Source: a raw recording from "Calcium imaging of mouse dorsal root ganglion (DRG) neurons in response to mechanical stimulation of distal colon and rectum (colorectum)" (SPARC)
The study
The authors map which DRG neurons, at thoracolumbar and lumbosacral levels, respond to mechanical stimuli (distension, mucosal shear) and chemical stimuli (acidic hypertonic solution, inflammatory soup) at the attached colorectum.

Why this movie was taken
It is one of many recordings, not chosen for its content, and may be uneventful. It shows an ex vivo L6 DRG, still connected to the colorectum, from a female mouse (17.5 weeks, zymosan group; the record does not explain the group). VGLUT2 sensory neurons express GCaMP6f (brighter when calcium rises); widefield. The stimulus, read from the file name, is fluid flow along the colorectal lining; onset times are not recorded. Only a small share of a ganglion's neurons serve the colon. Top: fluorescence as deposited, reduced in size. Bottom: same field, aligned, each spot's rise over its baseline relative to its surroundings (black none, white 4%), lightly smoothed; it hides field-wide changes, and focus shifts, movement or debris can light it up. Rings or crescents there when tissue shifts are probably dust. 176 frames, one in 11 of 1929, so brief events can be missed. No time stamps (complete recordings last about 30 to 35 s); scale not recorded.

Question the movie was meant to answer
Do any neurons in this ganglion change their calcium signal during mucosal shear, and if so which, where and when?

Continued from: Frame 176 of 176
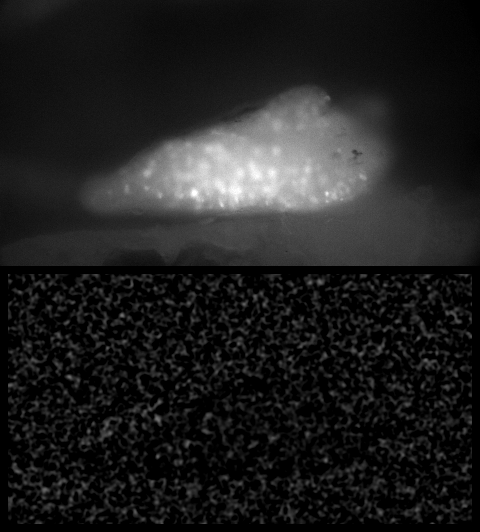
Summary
DRG neurons send one axon branch to the periphery and another to the spinal cord. Spikes started at colorectal endings can invade the soma, where calcium entry brightens GCaMP6f. Times are estimates, at about 0.18 s per sampled frame.

For the first 10 s or so, most afferents stayed near rest, and most transient signals fitted debris or tissue movement. One exception is a small soma at the lower margin of the blunt end, which brightened by about 5% and recovered between about 3.5 and 5 s. At about 10.5 s, one small afferent at the middle of the lower margin began to show raised calcium. It reached about 8% above its surroundings within roughly a second, held until about 12.5 s, then declined smoothly with a time constant near 10 s: about half its peak at 18 s, a quarter at 26 s and about 1% at the end. Spikes followed by sparse firing and slow clearance would produce this course; a small focus change near 12.5 s may have shaped part of it. A weaker spot beside a bright soma grew from about 6 s and was gone by about 25 s. Flickering mid-ganglion signals alternated with a spot outside the ganglion. The other resolved somata showed no convincing response.

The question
Yes, some neurons change their calcium, but a link to shear is not shown. The clearest is the small afferent at the middle of the lower margin: it emerges at about frame 58, is strongest at frames 63–69, is at about half its peak by frame 101 and almost gone at frame 176. Its soma-sized spot stays put and no other resolved soma rises with it, so focus or movement is an unlikely cause. In a recording of the same focal plane during probable colorectal distension, this soma brightened again by about 4%, though the tissue also moved then, which suggests that it serves the colorectum. The blunt-end soma, active around frames 19–26, is a probable second. The spot beside the bright soma remains unproven, and the mid-ganglion patches are most likely dust or movement, because they mirror a spot where there are no cells. Without flow onset times or repeats, the movie cannot show that shear drove either response, nor that the silent neurons are insensitive to shear. In similar L6 ganglia, nearly half of the colorectal afferents recorded responded to shear flow (PMC6513768).

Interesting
1. The small afferent's signal outlasted its rise by more than 10 s. GCaMP6f separates single spikes at up to about 4 Hz in this kind of preparation (PMC6513768), so the indicator alone is too fast to explain the tail. Sparse continued spiking, as in a slowly adapting afferent, or slow somatic clearance of a large calcium load could. Confidence is moderate. Recording its axon during timed flow would separate these causes.

2. Two somata behaved differently: one rose and fell within about 1.5 s, the other, some 7 s later, stayed raised for many seconds. They could be rapidly and slowly adapting endings meeting the flow at different times, or two unrelated spontaneous events. Confidence is low. Repeated flow with a recorded onset, and no-flow controls, would tell.

3. The spot beside the bright lower-margin soma overlapped the small afferent's activity, but began about 4 s earlier and ended sooner, so a shared input or coupling within the ganglion is poorly supported. A weakly firing small neighbour or a lasting optical offset are both possible. Confidence is low. Optical sectioning with a calcium-insensitive reference marker would distinguish them.

